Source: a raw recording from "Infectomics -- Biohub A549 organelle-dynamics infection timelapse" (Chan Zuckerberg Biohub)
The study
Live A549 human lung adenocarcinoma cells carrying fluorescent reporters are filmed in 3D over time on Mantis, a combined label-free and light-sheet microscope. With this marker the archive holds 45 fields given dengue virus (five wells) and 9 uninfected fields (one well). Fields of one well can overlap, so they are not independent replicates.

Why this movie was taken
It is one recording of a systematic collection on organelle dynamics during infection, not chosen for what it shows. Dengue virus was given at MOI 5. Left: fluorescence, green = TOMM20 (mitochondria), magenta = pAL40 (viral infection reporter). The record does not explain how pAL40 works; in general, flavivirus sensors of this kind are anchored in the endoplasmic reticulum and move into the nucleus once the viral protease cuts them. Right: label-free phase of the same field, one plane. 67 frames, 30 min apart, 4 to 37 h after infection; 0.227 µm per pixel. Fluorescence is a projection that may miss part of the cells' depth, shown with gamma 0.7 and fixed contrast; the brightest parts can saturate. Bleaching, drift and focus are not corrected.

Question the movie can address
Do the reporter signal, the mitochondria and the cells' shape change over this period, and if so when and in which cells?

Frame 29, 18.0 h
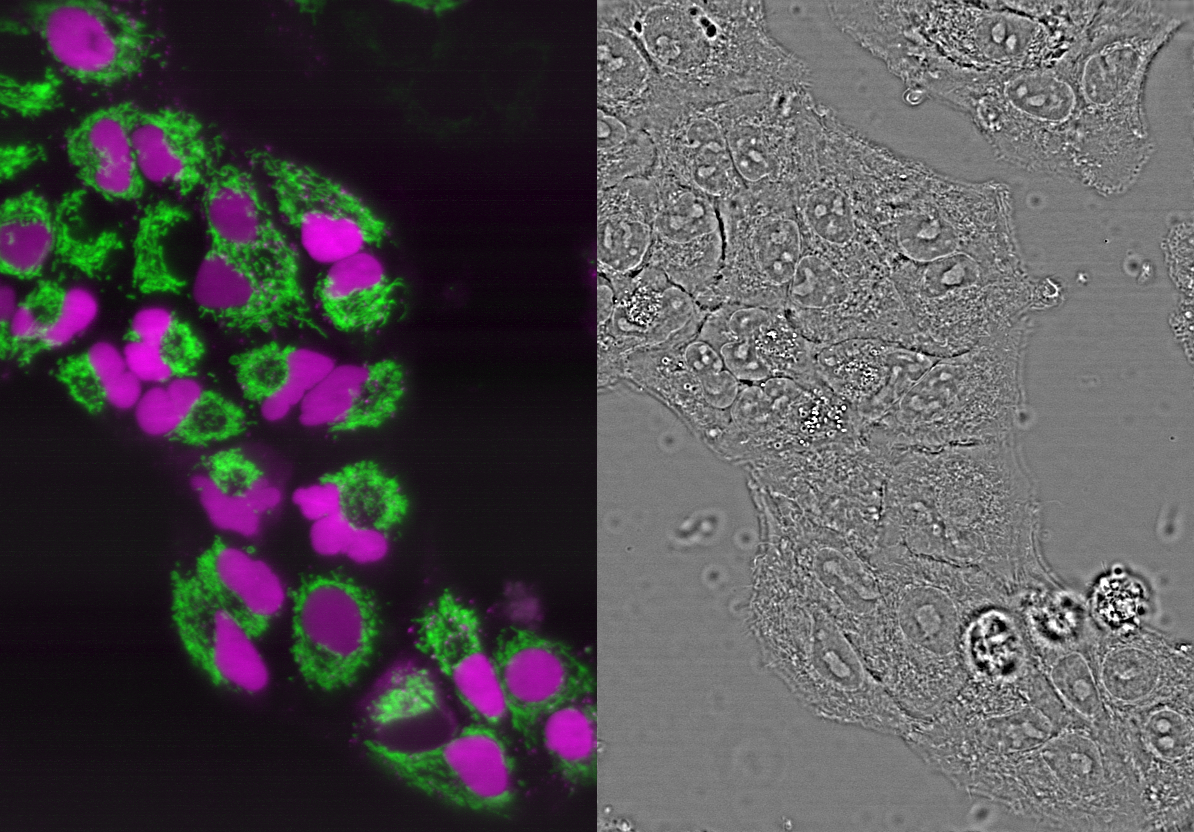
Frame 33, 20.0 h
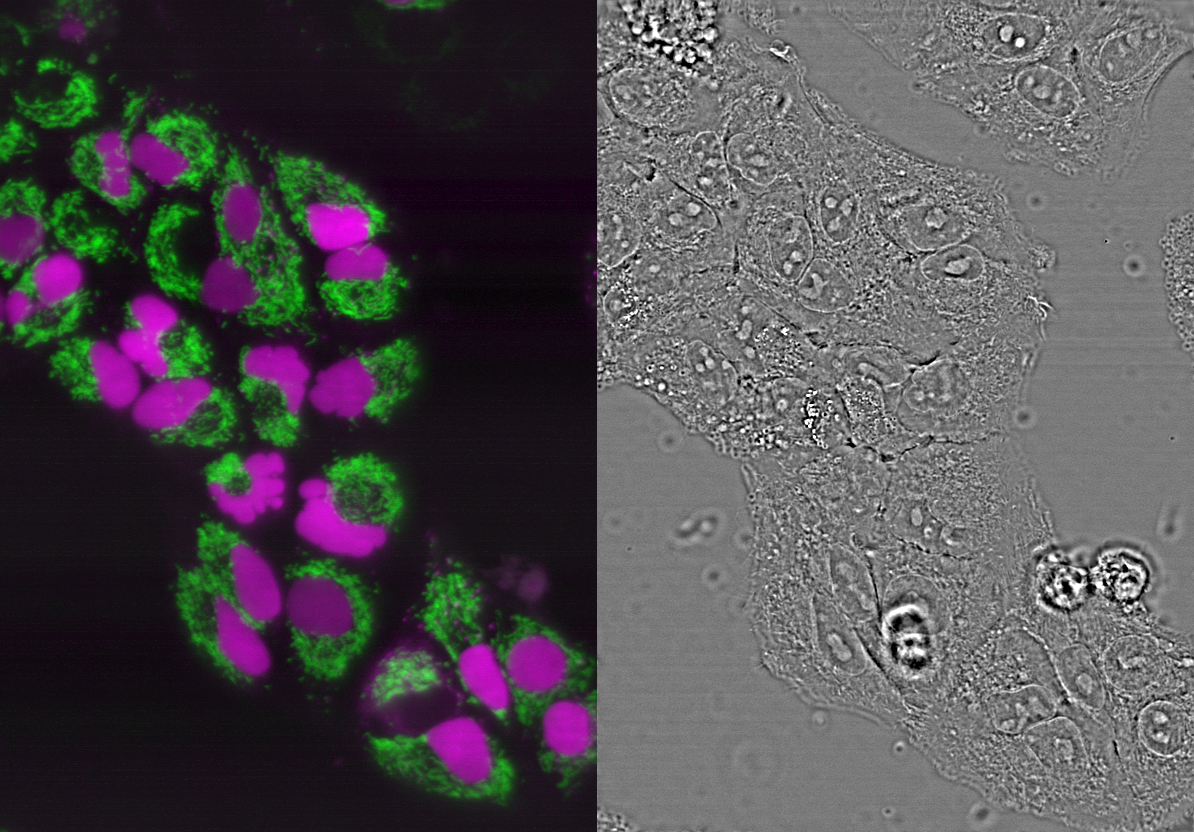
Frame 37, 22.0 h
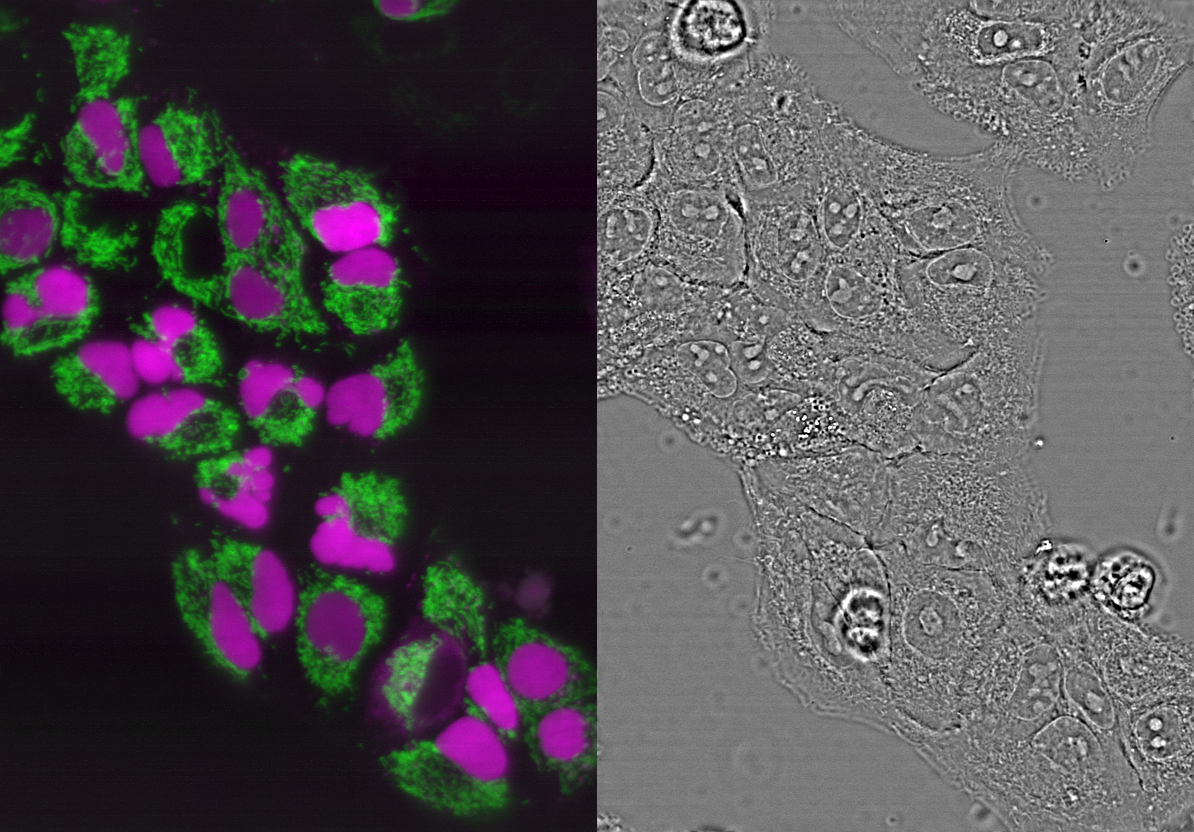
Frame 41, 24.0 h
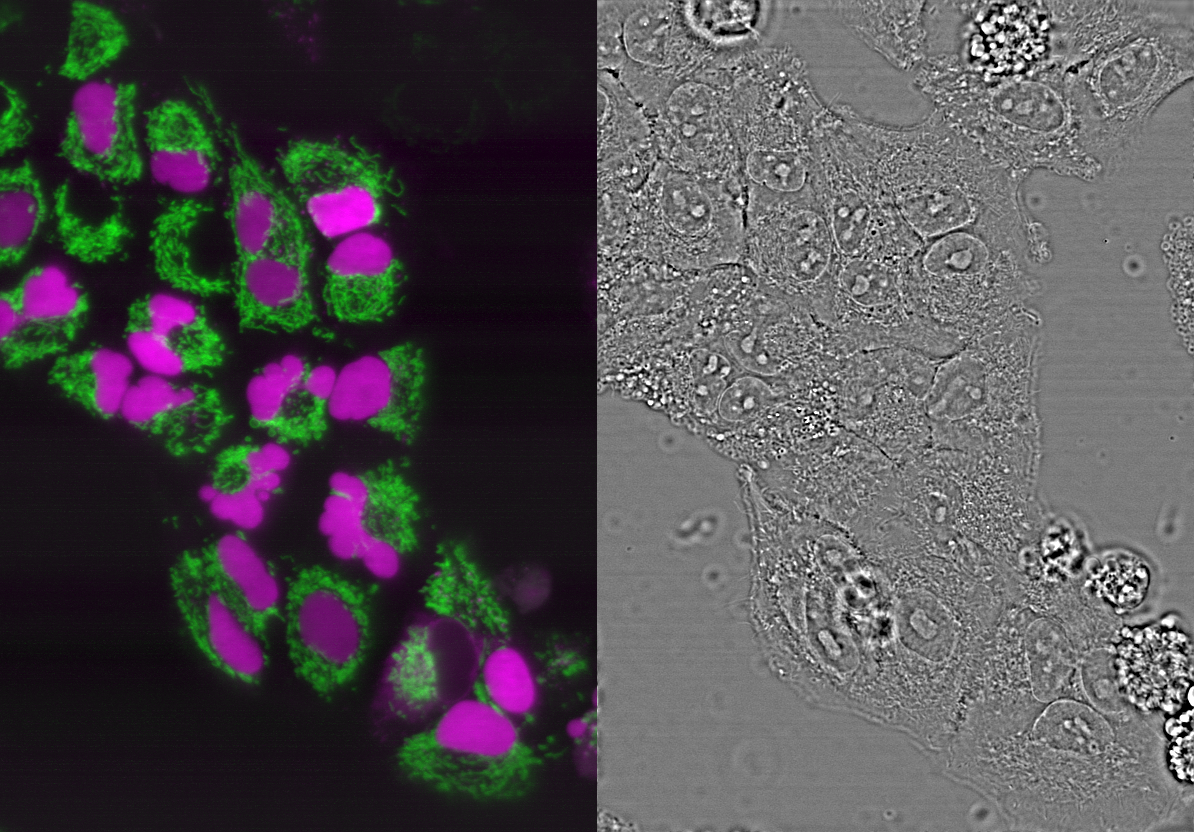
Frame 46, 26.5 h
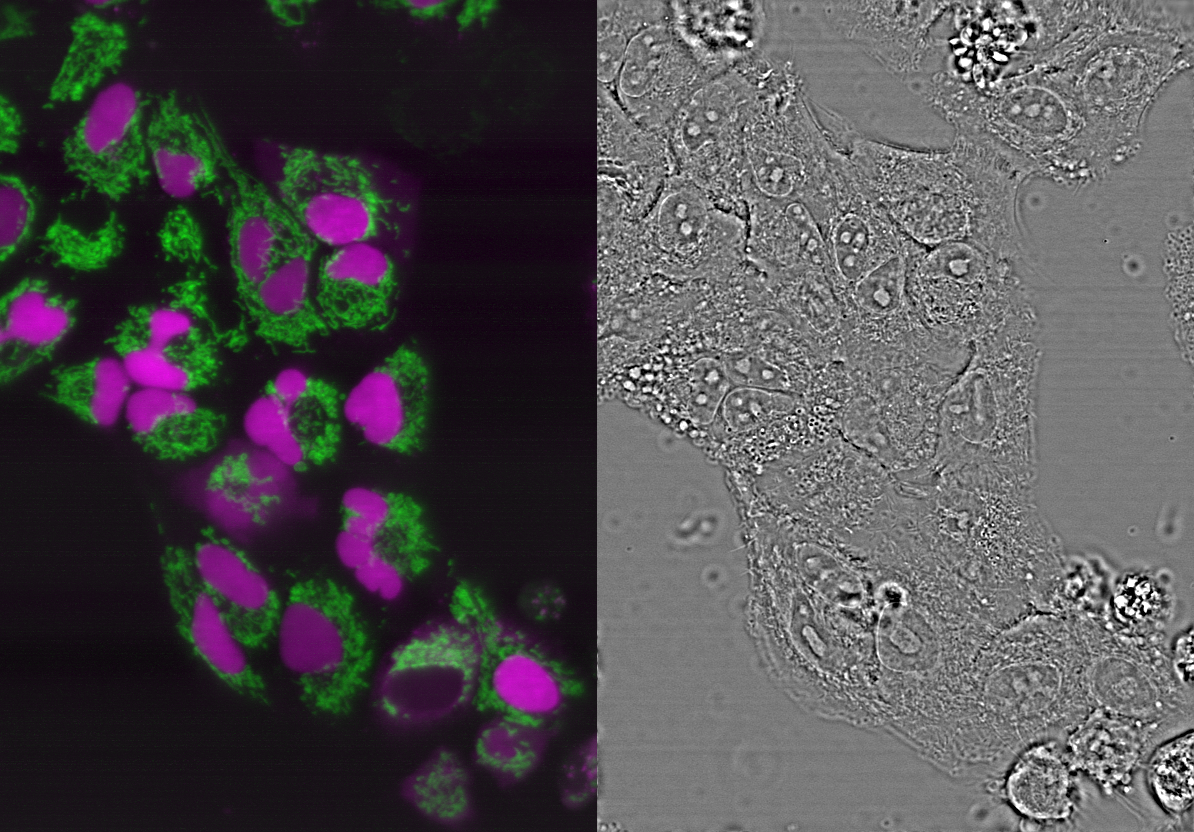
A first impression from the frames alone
One interphase nucleus loses and regains its reporter three times, at roughly even spacing. Seen: pAL40 floods the flat cytoplasm at 18-18.5, 22.5 and 26.5 h, and each time is nuclear again by the next frame or two. There is no rounding and no division. The three clear leaks are about 4 h apart, and none appears in the sampled frames from 27.5 to 37 h, when the nucleus has fewer, broader lobes. Known: a soluble nuclear reporter escapes when the envelope ruptures and is reimported after ESCRT-III/BAF repair. Inference: narrow lobes may reload mechanically after each repair, fail again, and stop failing once the nucleus relaxes. Three events in one cell cannot establish a period.

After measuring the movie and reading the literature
A lobed nucleus leaks and reseals repeatedly, irregularly
In one dengue-exposed lung cell, a misshapen nucleus spilled its fluorescent reporter into the cell and took it back three times strongly and probably twice more weakly within ten hours, resembling what misshapen nuclei in uninfected cells are already known to do.

The tests that would settle cause could not be run: there is no repair marker, no faster imaging and no scorable uninfected control, because without viral protease the reporter does not fill the nucleus. What follows is what was seen in two sister cells of one field.

A nucleus filled with soluble reporter behaves like a balloon of dye: if its envelope tears, dye floods the cell, and once sealed, nuclear import draws it back. A dengue-exposed A549 cell divides at about 13.5-14 h and its daughters acquire lobed nuclei. The left daughter then loses reporter into a flat, unrounded cytoplasm strongly at 18-18.5, 22.5 and 26.5 h and recovers it by the next frame. Nuclear signal falls by a quarter to a half as the cytosol rises. Total signal in the cell window changes much less, though it also drifts by 19% between non-leak frames. The right sister leaks once, at 17.5 h. Neighbours and background stay steady, so neither projection nor focus readily explains this. Envelope rupture and repair is the best inference.

The first reader's rhythm is not established. High gain shows two weaker leaks, at 17.0 and 19.5 h. The five episodes are then 1.5, 1.0, 3.0 and 4.0 h apart. The weaker two are less certain: the same patch rises as much at 28.5 h because of a dying neighbour. If they are rejected, three strong leaks remain 4 h apart, but three random events look that even about one time in ten, and 30-min frames can miss others. Nor did smoothing precede the end of leaking: solidity was 0.72-0.77 earlier and 0.68-0.72 just after the last leak, rising only from about 32 h.

Recurrence elsewhere is limited. Among three other dengue movies, one multilobed B4 nucleus shows a possible single leak, and four lobed B4 nuclei showed none over about 15 h. My detector finds only 3 of the 6 known episodes, so absence is weak evidence. Whether dengue matters cannot be told.

The dataset has no paper and its record does not mention this. The behaviour is known: in uninfected fibroblasts, nuclear blebs form within 12 h of mitosis and rupture 2.2 to 4.6 times each (PMC13761373), and misshapen HeLa nuclei also leak and recover (PMC5527285). Dengue is linked to altered envelopes and nucleoporin cleavage (PMC7354628), but I found no live repeated rupture in dengue-infected cells. What remains new is the setting, in one repeatedly leaking cell and its sister.

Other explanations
- Regular reload-and-fail cycle: about 5%. Five episodes are irregular, but if the 2 weak ones are rejected the 3 strong ones remain 4 h apart, which three events cannot establish.
- Leaks stop because lobes relax: about 10%. Smoothing comes about 5 h after the last leak. Better repair, or poorer visibility as the reporter dims, are open.
- Mitosis or abortive envelope breakdown: about 3%. No rounding, and the same lobed nucleus returns; real mitoses in this field round up and give two cells.
- Transient import block or open pores without a tear: about 5%. It would have to act and reverse within an hour in one cell. Dengue protease is reported to cleave nucleoporins (PMC7354628). Not excluded without a marker.
- Imaging or projection artefact: about 1% for the strong events. The projection type and depth are not known, so leak size, lobe shape and solidity are affected by it; it could not easily lower one nucleus and fill its own cytoplasm in a single frame while neighbours and background stay steady. Gamma was inverted assuming a black point of zero. 30-min sampling can merge or miss leaks, which makes every interval uncertain.
- Dengue-specific weakening: cannot tell.

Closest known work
Nearest: PMC13761373 (opened passages; Nucleus 2026, 'Nuclear blebs are rupture-prone plastic deformations'). Same: NLS-GFP time-lapse, blebs typically form within 12 h after mitosis, then repeated rupture (2.2 per bleb in wild type, 4.6 with VPA). Differs: mouse fibroblasts, no virus, single blebs rather than a multilobed nucleus. What is left as new: only the setting (dengue-exposed A549, viral protease reporter), in 2 sister cells.
- PMC5527285 (opened passages). Misshapen HeLa nuclei with NLS efflux and recovery; 56 events in 292 cells over 4 h, mean 15 min; 0 in 83 controls. Myosin phosphatase depletion, no virus.
- PMC8657813 (opened passages). Rupture, repair and compressive force in HT1080; high curvature cited as rupture-prone. BROX depletion, no virus.
- PMC8928808 (abstract only). Lamina dilution at high curvature favours rupture.
- PMC7354628 (opened passages). Dengue and Zika alter the envelope and cleave nucleoporins in Huh-7; the passages read show no live rupture and repair.
- PMC10933478 (opened). Text search for repeated rupture gave no match.

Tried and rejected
- Automatic tracking of the left nucleus jumped to a neighbour. Replaced by fixed patches and a guided segmentation; at frame 30 the mask fills the leaked cell, so its shape and ratio are not used.
- Patch z-scores were not used: intensities are quantised and the control patches have zero spread. Late patch rises at 33-34.5 h (top and right patches) appear to be neighbouring nuclei moving in.
- A cytosol-flood detector gave many motion and mitosis hits and flagged only some known leaks.
- A nuclear-dip plus cytosol-rise detector recovered frames 28, 30 and 38 but missed 27, 32 and 46 (3 of 6), so its negatives are weak. Its hits at about (330,190) at frames 46-47 are a dividing cell; I judged its frame 36 hit in another cell not a leak. Hits in A4 and the uninfected movie were not viewed.
- The uninfected field was rejected as a control: reporter does not fill the nuclei.
- HIV Vpr precedent: the search returned no paper on rupture, so it is not used.

